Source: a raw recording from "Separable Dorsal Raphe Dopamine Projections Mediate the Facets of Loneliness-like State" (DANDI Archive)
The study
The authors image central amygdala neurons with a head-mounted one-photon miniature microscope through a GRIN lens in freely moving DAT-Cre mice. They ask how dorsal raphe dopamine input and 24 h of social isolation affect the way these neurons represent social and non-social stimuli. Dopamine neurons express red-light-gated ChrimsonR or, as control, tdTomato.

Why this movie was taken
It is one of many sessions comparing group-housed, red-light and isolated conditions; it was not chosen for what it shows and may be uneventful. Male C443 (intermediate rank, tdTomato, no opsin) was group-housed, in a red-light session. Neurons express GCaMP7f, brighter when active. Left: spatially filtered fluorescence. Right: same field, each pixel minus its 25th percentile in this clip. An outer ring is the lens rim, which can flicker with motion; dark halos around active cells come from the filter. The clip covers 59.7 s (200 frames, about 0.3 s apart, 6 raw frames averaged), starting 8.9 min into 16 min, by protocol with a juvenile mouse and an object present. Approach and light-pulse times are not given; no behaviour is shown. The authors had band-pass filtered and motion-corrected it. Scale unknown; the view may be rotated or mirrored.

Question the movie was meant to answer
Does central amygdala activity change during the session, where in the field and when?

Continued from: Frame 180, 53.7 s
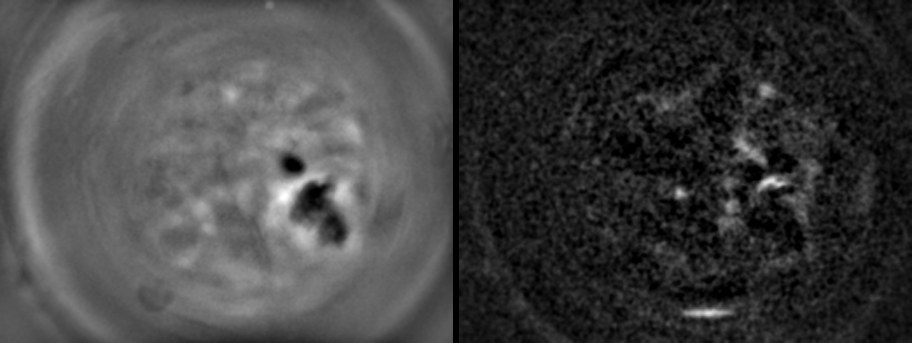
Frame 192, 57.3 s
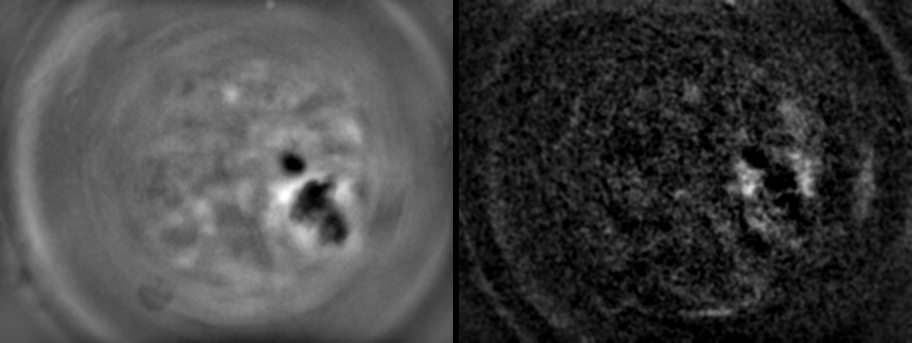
The two neurons that fired together are now clearing their calcium, while a new site probably becomes active between the dark patches. The neuron near the field centre keeps its compact GCaMP7f spot in place as it dims, still distinct at 55.5 s but barely above background by 57.3 s, almost 6 s after its peak. That long tail suggests firing tapered off, though slow clearance could contribute. Its companion nearer the large patch fades sooner, by about 55-56 s, probably after a shorter burst. Beyond the smaller patch, the outer site falls over about two seconds, already half gone before the arc between the patches collapses, so a real transient still fits it.

From 55.5 s a streak between the patches condenses into a bright compact spot by 56.1 s. The patches barely move during this rise, and at matching tissue positions earlier in the movie the spot was far dimmer. A neuron or process loading calcium is therefore more likely than sideways displacement, although a focus change cannot be excluded. A band on the patches' outer side, with a parallel arc at the rim, also swells to about 56 s while the tissue is steady; it may be peripheral cells or neuropil stretched by the lens edge. A different spot nearby at 56.7 s blurs by 57.3 s, too brief to call.

Only by 57.3 s does the brain clearly shift, turning the spot between the patches into a broad, dark-flanked patch.

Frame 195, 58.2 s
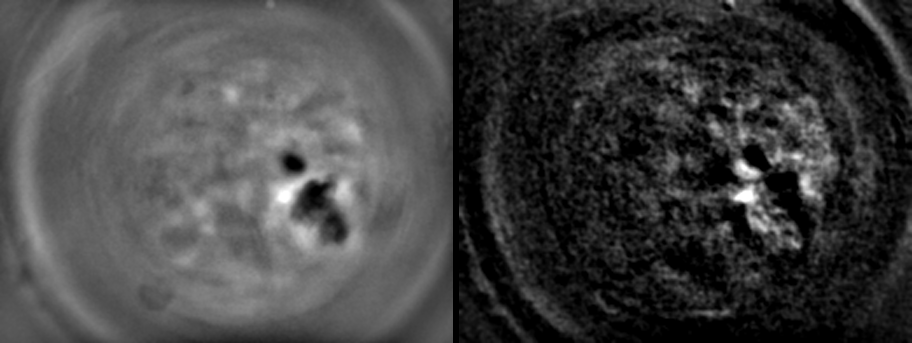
The central amygdala population probably does not join in a new recruitment here; the abrupt, widespread brightening at 58.2 s fits brain displacement better. It develops within one frame, about 0.3 s, as mottled signal around the smaller patch and outward to the margin, together with deep dark flanks and a stronger rim. Synchronous firing could raise many cells this fast, but would not by itself darken the neighbouring tissue or change the rim. The broad patch between the dark patches, elongated along the large patch by 57.6 s, splits into an arc and a wedge at 58.2 s, again unlike a fixed soma.

The neuron near the field centre leaves only a trace of GCaMP7f signal at 57.6 s and none distinct afterward, consistent with calcium returning to rest. A compact site beyond the smaller patch, already bright at rest, rises weakly at 57.9 s, before the largest shift. It could be a neuron firing modestly, but it flickers between frames and its resting brightness makes it sensitive to movement.

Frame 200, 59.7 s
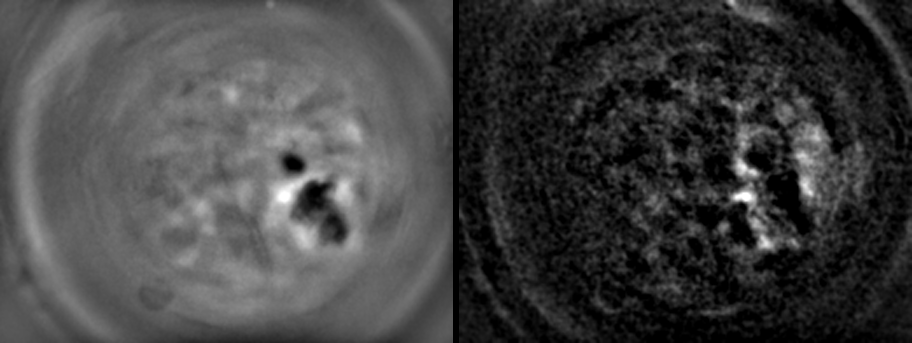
The central amygdala population still shows no convincing recruitment, and the brain probably stays displaced until the clip ends. The arc and wedge between the dark patches hold nearly the same form from 58.2 to 59.7 s, together with their dark flanks, for longer than most earlier shifts.

The mottled signal around the smaller patch thins, while a diffuse crescent between the patches and the nearby margin becomes more defined by 59.1 s. Active neuropil or blurred cells could contribute to it, but its sharp dark outer border and its onset with the shift favour altered tissue position or focus.

One faint, soma-sized GCaMP7f spot beside the large patch, on its field-centre side, is clearest at 59.1 s and stays in place. It lies where the soft source was active at 30 s and again around 50 s, and it was already faintly up at 57.6 s, before the largest shift, so modest renewed firing by that source is likely, though displacement may add to it.

Across the clip, the best-supported activity is sparse, moving among a few sites with brief overlaps, several of which fire more than once; nothing here links it to the juvenile, object or light.

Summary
Central amygdala neurons are mostly GABAergic and inhibit one another as well as their downstream targets. Firing admits calcium, so GCaMP7f brightens quickly and fades as calcium is cleared. In this clip, a few cells or tight clusters probably took turns being active, several more than once. One beside the smaller dark patch rose at 1.5 s and faded by 9.3 s; another beside the large patch fired at about 5.5 s. A site across the field rose to 4.2 s, never fully cleared, doubled again to a plateau at 17.7-18.9 s and was faint by 27.0 s. A central neuron began at 24.0 s. The broadest recruitment came at 28.8-31.5 s: the central neuron, sources beyond the smaller patch, a weaker spot and a diffuse patch overlapped, then mostly faded by 39.3 s. The centre became active again at 46.8 s, and at 51.3-51.6 s it brightened together with the neuron that had fired at 5.5 s. A bar stretched along the near lens edge, probably peripheral cells, rose at 17-20 s and 51-54 s. Brain displacement repeatedly altered the patch edges and dominated from 58.2 s. This animal lacks opsin, so red light should not have driven dopamine or glutamate release from these axons.

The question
Partly. Activity does change, sparsely and at different sites. The clearest evidence is the first neuron at 1.5-2.1 s, visible even without baseline subtraction; the compact central spot at 31.5 s, absent at 0.0 s and smaller again at 46.8 s; and the site across the field, active by 4.2 s and doubling again at 17.7-18.9 s while movement signals were low. Between the patches most brightness changes follow tissue position, except a spot at 55.5-56.1 s that brightened while the tissue was steady. The edge signals at 0.0 and 59.7 s fit displacement better than firing. The baseline subtraction also hides steady firing and most inhibition. One minute without approach or light times cannot show what triggered these changes, a trend across the session, or any effect of housing or dopamine.

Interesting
1. The central neuron's signal took about 4 s to halve after its peak near 30.6 s and 6-9 s to fade after its two main peaks, whereas this sensor halves in roughly a tenth of a second after a stimulus ends in visual cortex (PMC10060165). Tapering firing is likely, slow calcium clearance possible; confidence is moderate. Slice recordings pairing spikes with GCaMP7f, then deconvolution, would separate them.

2. Separate sites overlapped at 28.8-31.5 s, and two neurons rose together at 51.3-51.6 s with the near-margin source close behind. Yet one of that pair fired without the other at 5.5 s, and the other without it at 24-31 s and 46.8 s, so membership is flexible. Shared input or release from local inhibition could produce such small ensembles, but chance could too; confidence is low to moderate. Extracting cells across the whole session, comparing coactivity with time-shuffled traces, and silencing local inhibitory subtypes would test this.

3. Brain displacement came in episodes, some lasting over a second, and might track head movement or posture. The shifts left after motion correction are only a small fraction of a soma's width, yet they dominate the signal at the dark patches' edges. Displacement is fairly secure; the behavioural link is a guess. Synchronised video, a head accelerometer and a calcium-independent reference channel could test it and separate movement from firing.

